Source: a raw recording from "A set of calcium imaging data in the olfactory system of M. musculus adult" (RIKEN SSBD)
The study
In vivo two-photon GCaMP imaging of sensory neurons, their terminals in olfactory bulb glomeruli, and mitral/tufted cells, comparing activity during nasal airflow and during odors at several dilutions.

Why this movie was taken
It is one trial of a concentration series (butyric acid, 'Hex' and blank trials) in a tracheotomized mouse, made to compare odors and dilutions. Here the label reads 'Hex' (hexanoic acid or hexanal) at 1:2700. GCaMP3 is in mitral/tufted cells, probably their dendrites in glomeruli (inferred). Artificial sniffing is inferred at one cycle per 0.6 s. Stimulus times are not recorded; odor onset near 55 s is inferred from sampled trials of the series, and its end is unknown. Both panels show the same 509 x 24 µm strip, 0.66 µm per movie pixel. Top: fluorescence in gray. Bottom: dF/F against the mean of 48-53 s, blurred by 4 µm: black no change, red +30%, yellow +80%, white +150% or more, blue -25%, cyan -50%. The 207 frames, each a mean of 3 scans, are 0.106 s apart, from 48.0 to 69.8 s of a 73 s recording. Motion and bleaching are uncorrected; detector offset is not subtracted.

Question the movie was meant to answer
Does fluorescence in this strip change around the inferred odor time or with the sniff cycle, and if so where, when and in which direction?

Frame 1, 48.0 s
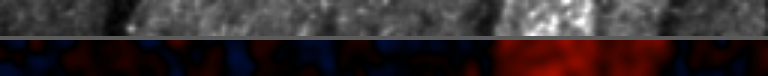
In the olfactory bulb, sensory neurons that share a receptor converge on one glomerulus, where they release glutamate onto the apical dendritic tufts of mitral and tufted cells. Local interneurons, many of them inhibitory, shape that input, so these output cells can be excited or suppressed. Some sensory neurons are also known to respond to airflow itself, so each artificial sniff can drive a glomerulus without added odor. GCaMP3, probably in the dendritic tufts here, reports the resulting calcium entry, although it smooths fast spiking. The trial asks what dilute 'Hex' adds to any airflow rhythm.

The strip appears to cross several glomeruli, with fine-grained neuropil separated by dark gaps that are probably unlabelled borders or vessels. Before the inferred odor onset, calcium is already unevenly distributed: one compartment about 60 µm wide is brightest, and it and its dimmer neighbor sit roughly 10–13% above their own 48–53 s means, while the remaining neuropil averages within 1% of baseline. The rise stops at the compartment edges, which favors local dendritic activity over a general brightness change. It could be one phase of a sniff-locked response or the tail of slower spontaneous activity; a single frame cannot separate these. The brighter resting signal alone could simply reflect more indicator.

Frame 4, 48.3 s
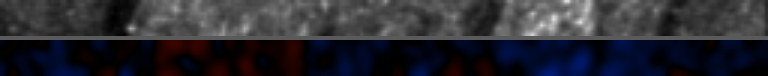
The dendritic tufts in the bright compartment and its dimmer neighbor lose their calcium signal quickly. They are still raised at 48.1 s, near their mean by 48.2 s and about 5% below it by 48.3 s. A fall this fast weakens the earlier idea of a slow spontaneous tail and fits the down phase of a sniff-locked response, in which calcium is pumped out once glutamate drive stops. The dip need not mean inhibition, because the reference mean includes the peaks.

A broad region about 130 µm wide, beside the far dark gap, behaves differently: it starts near baseline, rises by roughly 7–9% at 48.1–48.2 s, and is only patchily raised by 48.3 s. Its tufts therefore peak about 0.1 s later, probably because different glomeruli receive airflow-driven input, or local inhibition, at different phases. The staggered timing argues against a uniform brightness change, and the structures stay in place laterally, but focus shifts remain possible and repeated cycles are needed.

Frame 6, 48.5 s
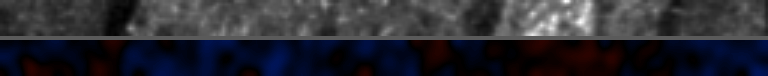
The tufts in the bright compartment appear to begin a new round of calcium entry. Their signal bottoms out at 48.4 s, about 11% below its mean, then climbs to just above it within one frame. Fresh glutamate from sensory terminals, probably driven by the next sniff, would produce such a quick reversal. The last high was at or before 48.0 s, so this timing suits a 0.6 s cycle, though one rebound does not establish a rhythm.

The broad region loses its late rise by 48.4 s and is still about 4% below its mean at 48.5 s, when the bright compartment has already recovered. This supports the earlier idea that its tufts follow at a later phase. The dimmer neighbor recovers too, from about 8% below its mean to near it. Because most of the strip dims at 48.4 s, a small focus shift or shared out-of-focus signal may deepen that trough, but neither easily explains the local rebound.

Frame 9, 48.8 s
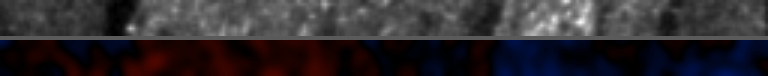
The mitral/tufted tufts repeat their staggered calcium cycle, now with the order resolved. The bright compartment and its dimmer neighbor peak together at 48.6 s, roughly 10% above their means, and remain raised at 48.7 s. By 48.8 s the bright compartment has slipped about 3% below its mean, while the neighbor is at it. The broad region barely rises at 48.6 s, peaks about 8% above its mean at 48.7 s, and is still about 4% up as the bright compartment falls.

Both groups return about 0.6 s after their previous highs with the same lag, which strengthens the sniff-locked reading. Probably each glomerulus receives airflow-driven glutamate at its own phase, with local inhibition perhaps adding delay. The opposite signs at 48.8 s argue against a uniform brightness change, although rhythmic tissue tilt remains possible. All this precedes the inferred odor onset, so it represents the baseline against which any odor effect must be judged.

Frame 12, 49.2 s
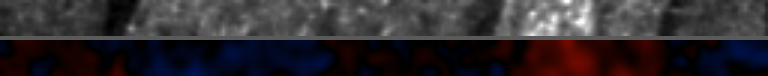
The mitral/tufted tufts in the bright compartment enter a third round of calcium entry, on schedule. After staying about 10% below their mean at 49.0–49.1 s, they jump to roughly 8% above it at 49.2 s, and the dimmer neighbor rises with them to about 4%. This comes 0.6 s after the 48.6 s high, so successive highs now fit the inferred sniff period. The one-frame rise probably reflects synchronized glutamate release from airflow-driven sensory terminals.

The broad region loses its late calcium rise by 49.0 s and remains about 3% below its mean at 49.2 s while the bright compartment recovers, so its lag persists.

One caution is that the swing from peak to trough within 0.4 s is quick for GCaMP3, whose signal usually decays over several hundred milliseconds. Rhythmic tissue motion may therefore add to the amplitude, although the tracheotomy separates breathing from nasal airflow and the structures hold their lateral positions.

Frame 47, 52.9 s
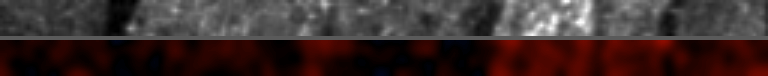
The mitral/tufted tufts are still cycling with airflow, with no clear net gain in calcium before the inferred odor onset. In the bright compartment, troughs of roughly 11–14% below the mean at 52.0 and 52.6 s each give way to highs about 10% above it at 52.2 and 52.8–52.9 s. The timing and swing resemble those near 49 s, as expected if each sniff still delivers a similar pulse of sensory glutamate.

The lag also persists: the broad region stays about 3% below its mean at 52.1 and 52.8 s while the bright compartment has recovered, then rises slightly at 52.2 and 52.9 s. The tissue past the bright compartment's dimmer neighbor also rises late, at a phase between the two, so delayed timing is not unique to the broad region. The widespread elevation at 52.9 s is therefore probably overlapping phases, not a new response. The strip-wide dip at 52.0 s keeps a shared motion or out-of-focus component possible.

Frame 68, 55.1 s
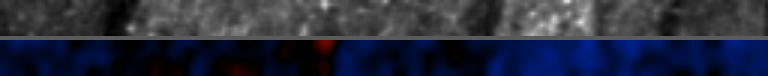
The mitral/tufted tufts are still following the airflow rhythm as the inferred odor onset arrives, with no clear response to 'Hex' yet. In the bright compartment, highs of roughly 7–8% above the mean at 54.0 and 54.6–54.7 s alternate with lows of about 14% below it at 54.3 and 55.0 s. The broad reduction at 55.1 s is therefore best read as the trough before the next sniff, not odor-driven inhibition. Earlier cycles predict renewed calcium entry near 55.2 s; a missed or enlarged rise would be more telling.

The broad region keeps its lag: it is about 3% below its mean at 54.6 s while the bright compartment is high, and still about 5% up at 54.8 s as that compartment returns to its mean. Odor may not have reached the receptors, or may be too dilute for these glomeruli. The small raised spot at 55.1 s, seen in one frame, is no larger than earlier flicker at that place, so it could be noise or slight movement of a bright structure.

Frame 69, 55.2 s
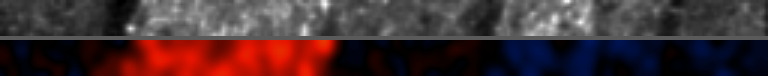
The broad region now responds strongly, probably to 'Hex'. Its mitral/tufted tufts go from near their mean at 55.1 s to roughly 25% above it at 55.2 s, well beyond their earlier 5–9% airflow peaks. They also rise at a phase when they usually still sit slightly below their mean, so the response starts a little early or simply climbs faster than an airflow pulse. Sensory neurons feeding this glomerulus probably bind the odorant and release glutamate together as the odor-laden sniff arrives, causing rapid calcium entry across the tuft.

The rise fills the region almost evenly from the dark gap to a sharp border with its neighbor, as expected for one glomerulus and hard to explain by strip-wide motion.

The bright compartment had already turned upward from its 55.0 s trough, about 14% below its mean, but has reached only about 5% below it. Its predicted rise is thus late or weakened. Lateral inhibition could do this, but so could a small timing shift; the next frames should help decide.

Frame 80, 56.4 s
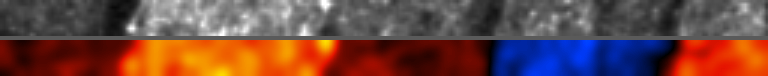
The odor, probably 'Hex', now splits the glomeruli into excited and suppressed groups. Tufts in the broad region reach roughly 50% above their mean at 55.4 s, partly relax at 55.6 s, then climb to about 65–70% at 55.8–55.9 s. They dip to about 40% by 56.2 s and recover by 56.4 s, so each sniff probably still delivers a glutamate pulse, with calcium not fully cleared between pulses. Tissue past the dimmer neighbor rises by under 10% at 55.4 s but by 30–40% from 55.8 s, one sniff later, perhaps because its receptors are less sensitive and odor is still building up.

The bright compartment keeps its sniff timing but loses most of each pulse: its highs reach only about 5% below its mean near 55.2 s and 13% below near 55.8 s, and it falls to about 23% below by 56.1 s, deeper than its earlier troughs. The neighbor sinks less, to about 17%. Weakening, not a timing shift, therefore explains the missing rise. In a blank trial of this strip, the bright compartment also dips by about 7% in this period yet keeps most of its sniff swing, so the loss of rhythm points to odor. Lateral inhibition from active glomeruli could explain it, as could odor reducing their sensory drive; calcium alone cannot separate these.

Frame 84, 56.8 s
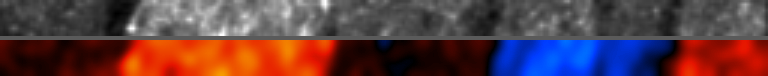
The odor-excited glomeruli complete another sniff-locked calcium pulse while the suppressed pair stays down. Tufts in the broad region climb from about 50% above their mean to nearly 70% at 56.5–56.6 s, then ease to about 40% by 56.8 s. This peak comes about 0.6 s after the last and is no higher, so each sniff probably still delivers glutamate onto a raised plateau that has stopped building. Tissue past the dimmer neighbor peaks with it or one frame sooner, at nearly 50%, before falling to roughly 25%.

The bright compartment manages only a faint high, about 19% below its mean near 56.4 s, and sinks to about 25% below it by 56.7–56.8 s. A small airflow rhythm thus survives, at roughly a quarter of its earlier swing, so the suppression is strong but incomplete. The deepening follows its neighbors' peak, which fits lateral inhibition, but it also coincides with this compartment's usual trough.

The tissue between these groups rises to about 15%, then returns almost to baseline, so it shows a weaker sniff-timed response.

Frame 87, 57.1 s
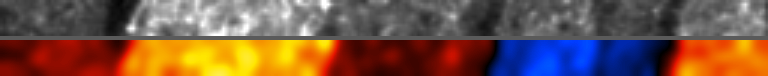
The odor-excited glomeruli receive another sniff-timed drive. Calcium in the broad region's tufts falls to about 40% above its mean at 56.9 s, then climbs to roughly 70% by 57.1 s. That is about 0.6 s after the last peak and at a similar height, supporting the plateau reading: each sniff probably renews glutamate release before the tufts clear the previous calcium load. Tissue past the dimmer neighbor rises in step, from about 25–30% to 50%.

Tufts beyond the far dark gap also rise, from about 6% to 16%, while those between the broad region and the suppressed pair rise to about 12%. These glomeruli may receive weak odor drive. Out-of-focus light from the active region could contribute, although beyond the gap the rise does not fade with distance from it over some 70 µm.

The bright compartment's fourth high is again a faint one, about 20% below its mean at 56.9–57.0 s. It comes slightly before its neighbors peak, at nearly the usual lead, which supports a residual airflow rhythm. Its continued suppression while the others rise rules out a strip-wide brightness change.

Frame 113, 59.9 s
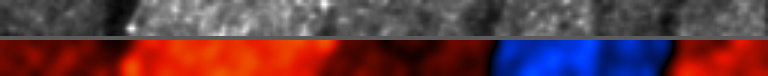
The odor-evoked split persists, but the two excited glomeruli now hold less calcium at their peaks. Tufts in the broad region cycle between about 35% and 64% above their mean, with peaks at 59.0 and 59.5 s, compared with roughly 40–70% near 57 s. Tissue past the dimmer neighbor drops from peaks near 50% to about 41%, with troughs near 17–20%. Each sniff probably still releases glutamate, but receptor adaptation, weaker release or growing inhibition could be trimming it. In other mice, habituation of glomerular responses after prolonged odor was traced mostly to the sensory neurons (PMC4585128). Bleaching alone would not explain it, because tissue beyond the far dark gap and between the groups builds up instead, to pulses of about 20%.

The second responder peaks slightly before the broad region, by less than 0.1 s, a small lead it already had before odor.

The bright compartment cycles between about 20% and 26% below its mean, with lows at 59.1–59.2 and 59.7 s, so a residual airflow rhythm persists. Its neighbor stays about 15% down, much as near 57 s. Suppression thus persists although its neighbors' excitation has eased, so it does not simply track their calcium.

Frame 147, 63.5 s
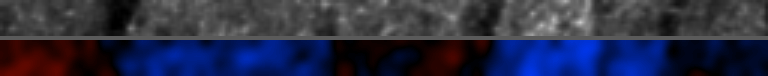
Excitation ends in the broad region, and the glomeruli leave the odor state at different rates, probably because 'Hex' has been switched off. Its mitral/tufted tufts give a last pulse of about 55% at 61.3 s, then decay through 20% at 61.6 s to their mean by 62.0 s. The next sniff adds nothing there, yet at 61.9 s it gives the strongest pulses so far in the other excited tissue: about 50% past the dimmer neighbor and nearly 30% both beyond the far dark gap and between the groups. Odor lingering on their receptors, or release from inhibition, could explain this contrast. A blank trial shows a smaller rise around this time, so an airflow change at valve switching may contribute.

The broad region then sits about 10% below its mean through 63.5 s, with a slight lift at 63.1 s. Afterhyperpolarization, lingering inhibition or adapted receptors could explain this undershoot. Tissue past the dimmer neighbor still pulses to about 30% at 62.4 s, but only 12% at 63.0 s, then reaches baseline. Its drive outlasts that of the earlier, stronger responder, so simple washout by sensitivity is insufficient and the lower-sensitivity idea weakens.

The bright compartment is at its lowest, almost 30% down, near 61.6 s, then regains a clear sniff rhythm: its highs are about 13% below its mean at 62.4 s and 6% at 63.0 s, before a trough near −20%. Suppression is easing but outlasts the broad region's excitation, so direct inhibition from that region alone cannot sustain it.

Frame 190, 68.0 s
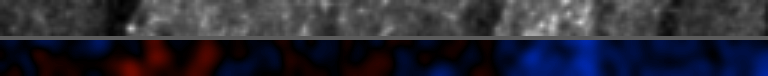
The glomeruli settle back into their airflow rhythm, with nearly full pre-odor calcium swings. Broad-region tufts stay below their mean until about 64.7 s, then alternate around it again, about 6% below at 67.6–67.7 s and 3% above at 67.9 s, highest near the far dark gap. Their undershoot has thus worn off, which argues against bleaching as its cause and fits fading inhibition, afterhyperpolarization or adaptation.

The bright compartment regains highs at or slightly above its mean by 64.2 s, about 3% above at 64.8 and 65.5 s and 2% at 67.8 s, with troughs near −15 to −19%. The swing of roughly 20% is close to the pre-odor 23%, while the whole cycle sits about 7% lower. Sniff-driven entry has therefore largely returned, and the downward offset could be lingering inhibition, weaker sensory drive or slow fading of the indicator. The old lag also returns: the broad region is low at 67.2 s when this compartment has recovered, and near or slightly above its mean at 68.0 s as it falls.

Tissue past the dimmer neighbor now cycles mostly below its mean, by about 5% on average, so it may carry a mild after-suppression. The lift beyond the far dark gap has subsided to small fluctuations, as expected once odor drive has ended.

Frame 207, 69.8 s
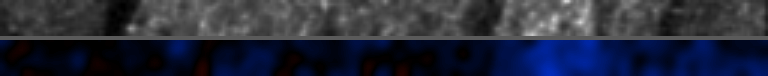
The glomeruli finish the recording on the airflow rhythm, with the bright compartment's mitral/tufted tufts riding lower than before odor. Their highs at 69.0–69.1 and 69.7 s lie one 0.6 s cycle apart and reach about 2–5% below the mean, and the lows at 68.7 and 69.4 s reach about −19%. Before odor the cycle ran from about +10 to −13%, so highs and lows are both down, the highs more. The highs had climbed slightly above the mean a few seconds earlier, so this late sag is not simply odor suppression that never lifted. In a blank trial the same compartment's highs also end about 5% lower, so bleaching or drift probably explains part of the loss, with lingering inhibition or weaker glutamate release from adapted terminals as candidates for the rest.

The broad region keeps its lag: it is about 5–9% low at 69.0 and 69.5 s as the bright compartment recovers, then returns near its mean about 0.1 s later. That lag is the same 0.1 s as before odor, so the odor left the staggered sniff timing intact.

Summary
Sensory neurons sharing a receptor excite mitral/tufted dendrites in one glomerulus, while local circuits can suppress them. From 48 to 55 s, the bright compartment and its dimmer neighbor had calcium pulses every 0.6 s, from about +10 to −13% in the bright one, and the broad region followed about 0.1 s later with smaller pulses. Airflow itself probably drove them.

At 55.2 s the broad region rose about 25%, then reached about 70% by 55.9 s. It held a plateau with sniff-timed pulses that faded slowly, gave a last pulse at 61.3 s and was back at its mean by 62.0 s. Tissue past the dimmer neighbor joined strongly one sniff later. The bright compartment fell to 20–26% below its mean, its sniff pulses shrinking to about a quarter.

The broad region then undershot until about 64.7 s before resuming small pulses. The bright compartment regained a rhythm by 63 s and highs near its mean by 64.2 s, with about 80% of its earlier swing. Odor probably caused both changes, through receptor activation in one group and inhibition or reduced sensory drive in the other.

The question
Yes, fluorescence changes with both, and the movie answers clearly where, when and in which direction. Sniff-period changes occur before odor, with different glomerular timing. Around the inferred onset, the broad region increases at 55.2 s, tissue past the dimmer neighbor follows by 55.8 s, and the bright pair decreases. Tissue between them and beyond the far dark gap gains smaller sniff pulses that grow to nearly 30% at 61.9 s.

A blank trial of the same strip keeps the airflow rhythm and shows no such excitation. Its bright compartment still dips by about 7% from 55 to 61 s, so part of the suppression is not due to odor. Cause is therefore answered only partly: stimulus and sniff times are inferred, and few trials were compared. Percentages are underestimates, because the detector offset remains, and are not strictly comparable between compartments. Motion may add to small rhythmic swings, but opposite changes meeting at stable borders are hard to explain by motion or bleaching.

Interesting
1. Suppression does not scale with its neighbors' excitation. With 'Hex' at 1:100 the broad region rises more (about 70% on average against 50%), yet the bright compartment falls less (13% against 23%), though its sniff rhythm almost vanishes. Simple lateral inhibition from these neighbors would predict a deeper fall. Inhibition from a few scattered glomeruli (as in PMC6367436), altered sensory drive, or added excitation or stray light could explain it. The comparison is two trials; imaging sensory terminals and tufts together across dilutions would test it.

2. Odor scales the sniff response without retiming it. The broad region's pulses keep the same phase before, during and after odor, within about 0.02 s, although pulse size nearly triples. If this holds, sniff phase could label a glomerulus independently of odor strength. Confidence is fairly high for this trial; faster scans with recorded airflow would test it.

3. Odor-excited glomeruli start and stop separately. Tissue past the dimmer neighbor started a sniff later and still pulsed at 61.9–63.0 s, after the broad region's pulses had stopped. In the 1:100 trial the late start and the pulse at 61.9 s recur. Different receptor kinetics, odor clearance, release from inhibition or an airflow change at valve switching could explain this. A measured odor trace, then blocked inhibition, would separate them.

